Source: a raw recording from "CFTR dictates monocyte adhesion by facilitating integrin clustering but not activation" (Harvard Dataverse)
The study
The authors ask how CFTR, the channel mutated in cystic fibrosis, affects monocyte adhesion. Flow-chamber recordings were made on three experiment days, with or without the chemokine CCL2 and with 0, 10 or 50 µM CFTR inhibitor.

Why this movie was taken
It is one of several fields of the condition without inhibitor and without CCL2 (the latter inferred from the folder label), 15 September 2022. 'Adherence' names the assay, not what each cell does. The sheets label the run '5P10I'; the paper describes a P-selectin and ICAM-1 coating. Monocyte source (human blood in other folders), shear stress and time since perfusion began are unknown. Single transmitted-light view with DIC-like relief, no fluorescence; integrins are not labelled, so their clustering and activation cannot be seen. Dark bands at top or bottom appear to be channel walls. Flow is right to left (inferred). 512 x 512 px, about 0.97 µm per pixel (inferred); 30 raw frames, 0.1 s apart (inferred), 0 to 2.9 s; no registration or shading correction. The excerpt is too short to show long-term behaviour.

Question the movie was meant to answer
Under flow, without CCL2 or inhibitor, how does each monocyte in the field behave over about 3 s: does it stay in place or move, and how fast?

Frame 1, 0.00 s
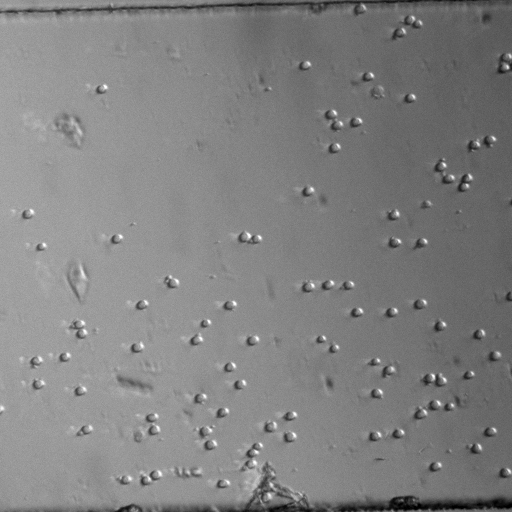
Monocytes are being perfused over a surface that mimics inflamed endothelium, reportedly coated with P-selectin and ICAM-1. In other work, PSGL-1 on the monocyte's microvilli catches P-selectin through bonds that form and break quickly, so the cell tethers and rolls under shear. β2 integrins such as LFA-1 then bind ICAM-1. When chemokine signalling, for example CCL2 through CCR2, shifts them to high affinity, the cell arrests and later spreads. The study asks whether CFTR influences this sequence. With no inhibitor and apparently no CCL2, this field should show how selectin binding and basal integrin activity hold monocytes by themselves.

Dozens of cells lie in focus near the coated surface, singly or in pairs and short rows. Nearly all are compact and round, roughly 10 µm across, without broad lamellipodia, so most have not spread. That fits either rolling or early arrest, and one frame cannot separate these or exclude cells merely passing close to the wall. The close neighbours might reflect capture by already bound cells, but chance or clumping would look similar. One spindle-shaped cell appears spread, though its identity is uncertain. The pale smears beside cells also accompany debris, so they are probably optical rather than membrane tethers.

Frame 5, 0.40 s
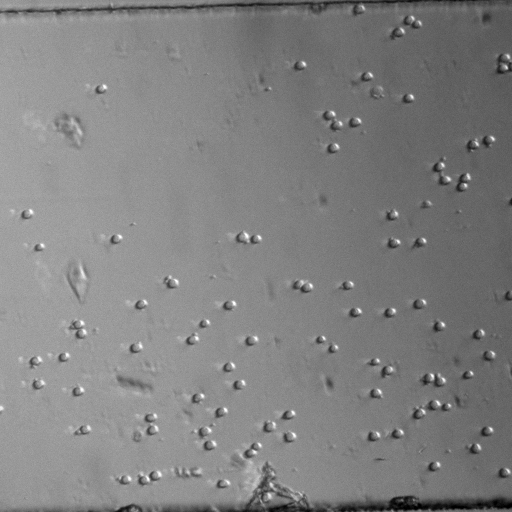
Most monocytes are rolling slowly, which favours rolling over free passage near the wall: they typically shift about 1 µm downstream, near 3 µm/s, while the spindle-shaped cell and surface debris stay put. A few cover 4–5 µm, several creep less than 0.5 µm, and one round cell near the downstream end does not move measurably. This spread fits each cell being held by a small, changing number of P-selectin–PSGL-1 bonds, perhaps with weak integrin braking, although the bonds themselves cannot be seen.

Three cells show how easily that hold fails. One isolated cell creeps, then at 0.3 s is replaced by a faint trail running some 200 µm downstream, so it detached and was swept away. Another, beside the debris near the channel wall, leaves its place between 0.3 and 0.4 s; a blurred cell now lies about 15 µm further on, just beyond a touching pair, so this looks like a slip whose outcome is undecided. The middle cell of a row of three creeps, blurs, then appears to skip about 23 µm past its downstream neighbour within 0.1 s. It probably lost its bonds and was slowed by new ones, or by contact with that neighbour.

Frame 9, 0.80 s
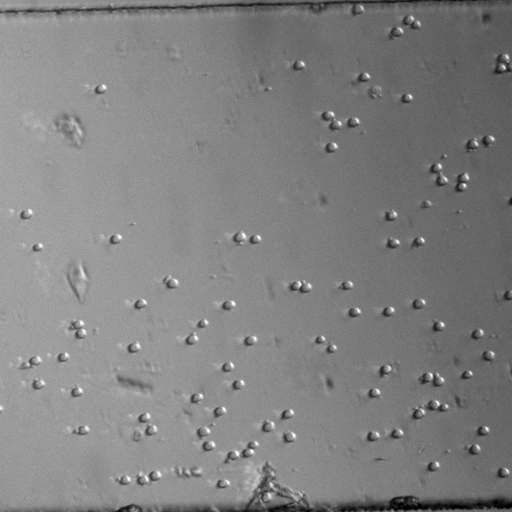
Detached monocytes can be caught again, even far from where they let go. The cell that slipped beside the wall debris is sharp by 0.5 s about 17 µm from its old place, just downstream of a pair, still carrying the same small appendage, and then creeps with them; it rebound rather than arriving from free flow. A small cell beside a larger one vanishes between 0.6 and 0.7 s, and a faint trail at 0.7 s runs along its flow path for roughly 300 µm. At 0.8 s a similar small cell sits on that path against a bound cell near the downstream end. It is probably the same monocyte, carried about 350 µm within 0.2 s and recaptured. Bound monocytes do tether passing ones through L-selectin–PSGL-1 in other work (PMC6527602), so that neighbour may have helped, though P-selectin on the surface could suffice.

Most others keep rolling near 3 µm/s. One cell lying beside another hardly moves at first, advances about 5 µm between 0.5 and 0.7 s, then slows, while its neighbour creeps under 2 µm. Because the two share nearly the same flow, a lost P-selectin bond cluster followed by rebinding is a better guess than a change in shear.

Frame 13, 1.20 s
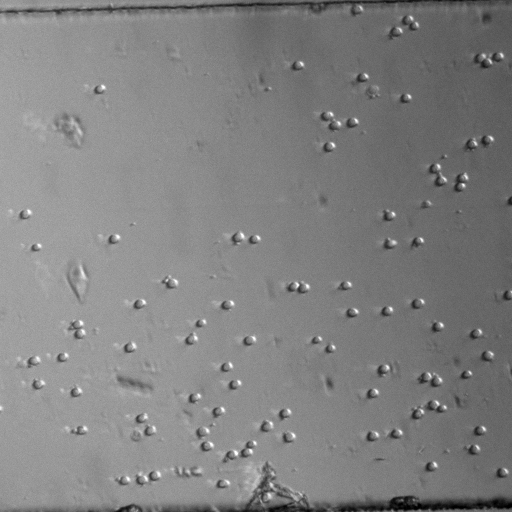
Selectin-type rolling continues, and a cluster at the upstream edge shows two monocytes slipping past a third that keeps its hold. Most monocytes still creep about 1 µm downstream, near 3 µm/s; a few average 8–10 µm/s, and others stay almost motionless. In the cluster, the uppermost cell stays sharp and advances only about 4 µm between 0.9 and 1.1 s. The two cells beside it blur, swing past it by roughly 12–20 µm and end up on its downstream side, where they nearly stop. Their wall bonds probably failed under load and new ones formed as they tumbled, while the third cell's bonds slipped only a little. Contact with that cell may have steered and slowed them, although which of the two became the leader is uncertain.

On one isolated roller, a surface bump shifts from the upstream to the downstream side, consistent with rotation, though a changing protrusion could look similar. Near the downstream end, the small cell that appeared beside a larger neighbour at 0.8 s holds for about 0.3 s, then fades to a ghost at 1.2 s, probably detaching. So its capture was brief, while the neighbour stays: hold strength differs between cells even in similar flow.

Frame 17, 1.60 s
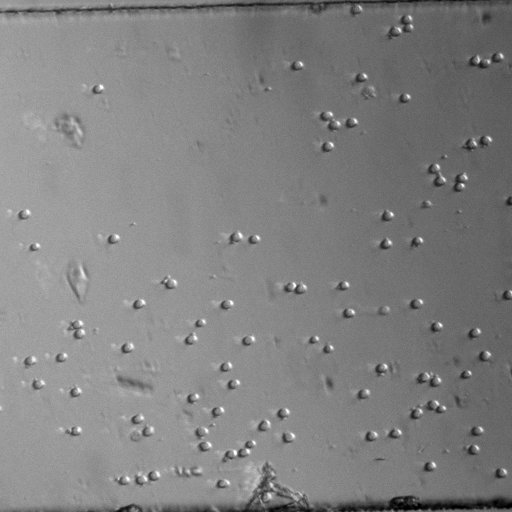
A rolling monocyte now appears caught in the act of letting go. The middle cell of a row of three creeps until 1.5 s, then at 1.6 s leaves a faint image near its old place with a streak running downstream. It probably spent part of the exposure bound, then lost its last bonds and accelerated. This supports reading the earlier disappearances as detachment, although the cell's fate is not yet visible.

Cells in contact also pivot around firmer neighbours. In the trio near the channel wall, the rear cell blurs at 1.3 s and has swung about 5–6 µm around its partner by 1.4 s, coming to lie against the leading cell, while the others barely move. In the upstream trio that slipped earlier, the leading cell advances a similar distance but slows throughout, covering about 4 µm by 1.4 s and little more afterwards, while the rear cell stays put; its hold is still tightening after the slip. Cell–cell contact may guide these moves, but unequal wall bonds could explain them.

Most monocytes still roll near 3 µm/s; one isolated cell covers 8–9 µm, about 20 µm/s, without leaving, so weaker braking can still sustain rolling.

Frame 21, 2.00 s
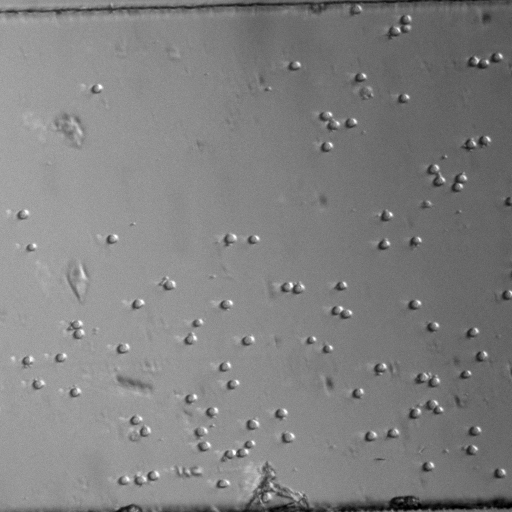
The monocyte that was letting go at 1.6 s has been recaptured, so that release ended in a skip downstream, not loss. It travels about 43 µm within 0.1 s, over 100 times the usual rolling rate, to lie blurred beside its downstream neighbour at 1.7 s. It is sharp by 1.8 s and then creeps. It probably stayed close enough to the surface to form new P-selectin bonds; contact with the neighbour may have slowed it, although that cell was hardly displaced.

Smaller slips fit a partial loss of bonds followed by rebinding. One cell near the wall debris jumps about 8 µm between 1.7 and 1.8 s, then slows; another blurs at 1.9 s and is sharp again 0.1 s later, about 5 µm on. Rebinding is not assured: a cell with a small attached companion disappears by about 1.8 s, probably detached. Most others still roll near 3 µm/s, with no visible spreading.

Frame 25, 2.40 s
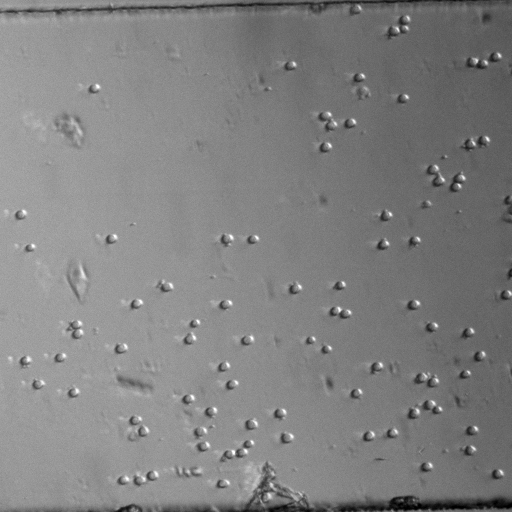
Contact with a bound neighbour does not guarantee that a monocyte is held. The downstream member of a touching pair near mid-channel fades at 2.1 s, with a faint trail leading downstream in the same exposure, and is gone by 2.2 s. No newly stopped cell appears along its path by 2.4 s, so it was probably carried away after its last P-selectin bonds failed. Its partner stays and creeps about 3 µm over the interval without an obvious jump, so the loss fits weak bonding of one cell better than a general surge in shear. It also suggests that any cell–cell adhesion between the two was too weak or brief to hold the departing cell.

Most others continue near 3 µm/s. A few cover about 4 µm, including one upstream cell that barely moves until 2.1 s, then advances mainly by 2.3 s, as uneven bond turnover would predict. Almost every round cell still creeps; only one near the downstream end stays fixed, and it too remains round, so integrin-mediated arrest stays unproven. At the upstream edge, a blurred cell-like object appears beside a bound cell at 2.4 s; it may be a new arrival, but capture is not yet shown.

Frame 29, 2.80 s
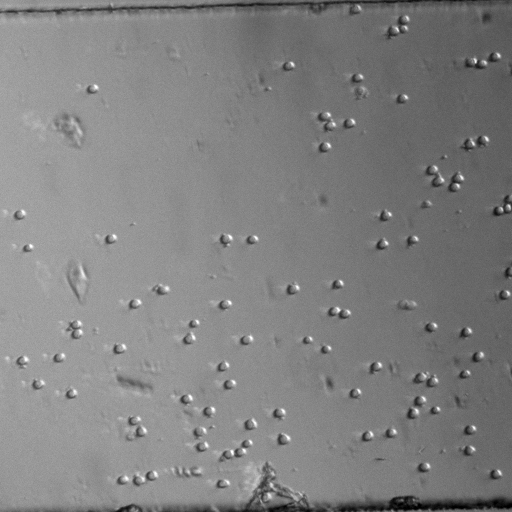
The suspected arrival at the upstream edge now looks like real capture: two cells sharpen beside the bound cell by 2.6 s and barely move afterwards. New P-selectin bonds probably hold them, though they may have been rolling just outside the field rather than coming from free flow.

A trio shows rebinding again. Its middle cell creeps until 2.5 s, blurs at 2.6 s, and by 2.7 s sits sharp about 8 µm away, against its downstream neighbour. That neighbour shifts only about 1 µm, so it may have acted as a stop while the slipping cell formed new bonds. The third cell, which it had been touching, stays behind, so that contact did not hold it.

An isolated roller creeps until 2.7 s, then at 2.8 s becomes a faint smear about 19 µm long. This is motion within the exposure rather than cell spreading, and probably marks bond failure; loss or recapture is undecided. Most others keep rolling near 3 µm/s, and a few hardly move. Without CCL2, adhesion here remains mostly reversible over these seconds.

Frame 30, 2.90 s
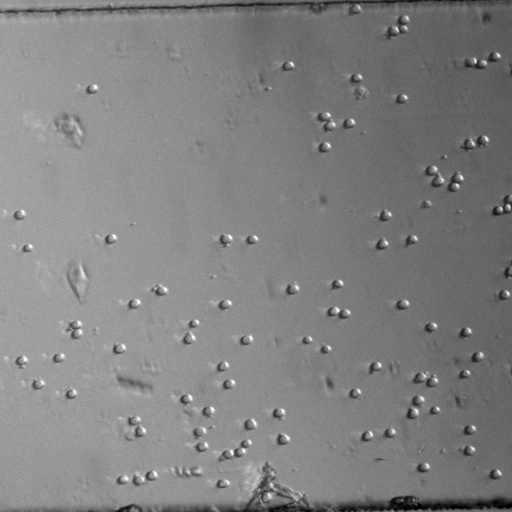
The isolated monocyte that lost its hold at 2.8 s has regained it, after slipping only about one cell diameter. It is sharp again at 2.9 s, and its new place matches the downstream half of the earlier double image, whose two lobes lie about 8 µm apart. The slip was therefore probably nearly complete within that exposure, although blended frames could look similar. Since no neighbour lies close enough to stop it, contact with another cell is not required for recapture. New P-selectin–PSGL-1 bonds forming while the cell stayed near the wall are the likeliest brake.

Other monocytes move about 1 µm or less, with no clear new loss or capture, and remain round. Over the whole 2.9 s, most creep at about 3 µm/s, punctuated by slips, recaptures and a few losses. This fits selectin-dominated rolling without CCL2. The nearly still cells may have stronger integrin holding, but so short a record cannot separate arrest from very slow rolling.

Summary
Monocytes roll when PSGL-1–P-selectin bonds form at the leading edge and break at the rear. In other work, chemokines such as CCL2 then activate β2 integrins to arrest them on ICAM-1 (PMC13685610). The movie shows mainly the rolling stage. From 0 to 2.9 s, most cells creep downstream at about 3 µm/s and stay round. Slips interrupt this. By 0.4 s one cell skips about 23 µm and another slips about 17 µm past the wall debris; at 0.9–1.1 s two members of an upstream trio swing past the third; at 1.6–1.7 s a cell jumps about 43 µm. All regain their hold, probably by forming new bonds. An isolated cell slips about 8 µm at 2.8 s and holds again at 2.9 s, so a touching neighbour is not needed. A small cell lost at 0.6–0.7 s probably is the one caught about 350 µm downstream at 0.8 s, only to go again by about 1.2 s. Others vanish at 0.2–0.3, about 1.8 and 2.1–2.2 s; trails at 0.3 and 2.1 s show cells carried off. Two arrivals hold at the upstream edge from 2.4–2.6 s. No cell visibly spreads. Adhesion here is therefore mostly reversible, although the bonds themselves are unseen. In a companion CCL2 field from the same day, more than half of tracked objects moved under 1 µm in 2.9 s, consistent with CCL2 favouring arrest.

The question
Partly answered. Of the round cells followed throughout, all but one move steadily downstream, covering about 3–21 µm (1–7 µm/s, commonly near 3); one briefly reaches about 20 µm/s. One normal-sized cell near the downstream end does not move. Several slip 5–43 µm within 0.1–0.2 s and resume creeping (0.4, 1.1, 1.7, 2.7, 2.9 s), and a few leave. Identities are uncertain during jumps, and speeds depend on inferred scale and timing. Three seconds cannot separate arrest from very slow rolling, and one condition cannot show what CFTR does.

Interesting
1. One cell holds without added chemokine. Near the downstream end it stays put for 2.9 s while a neighbour about 23 µm away rolls about 14 µm. Basal integrin activity or denser coating could explain this. The difference is clear, the cause is not. Test with β2-blocking antibody, ICAM-1-free coating and longer recording.

2. Weak hold may belong to the cell. The cell that skipped by 0.4 s rolls on at about 7 µm/s, faster than its partner, and is lost at 2.1–2.2 s; the small cell probably let go twice. Low PSGL-1 or few microvilli might explain it. These are two cases with identities inferred across jumps, so confidence is low. Test by tracking repeat slips and staining PSGL-1.

3. Two pale, granular cell-like bodies travel about 9 and 17 µm, like rollers. They might be dying cells that keep selectin ligands, or another cell type. Their motion is clear; their identity is a guess. Test with viability dye, CD14 staining and P-selectin blockade.

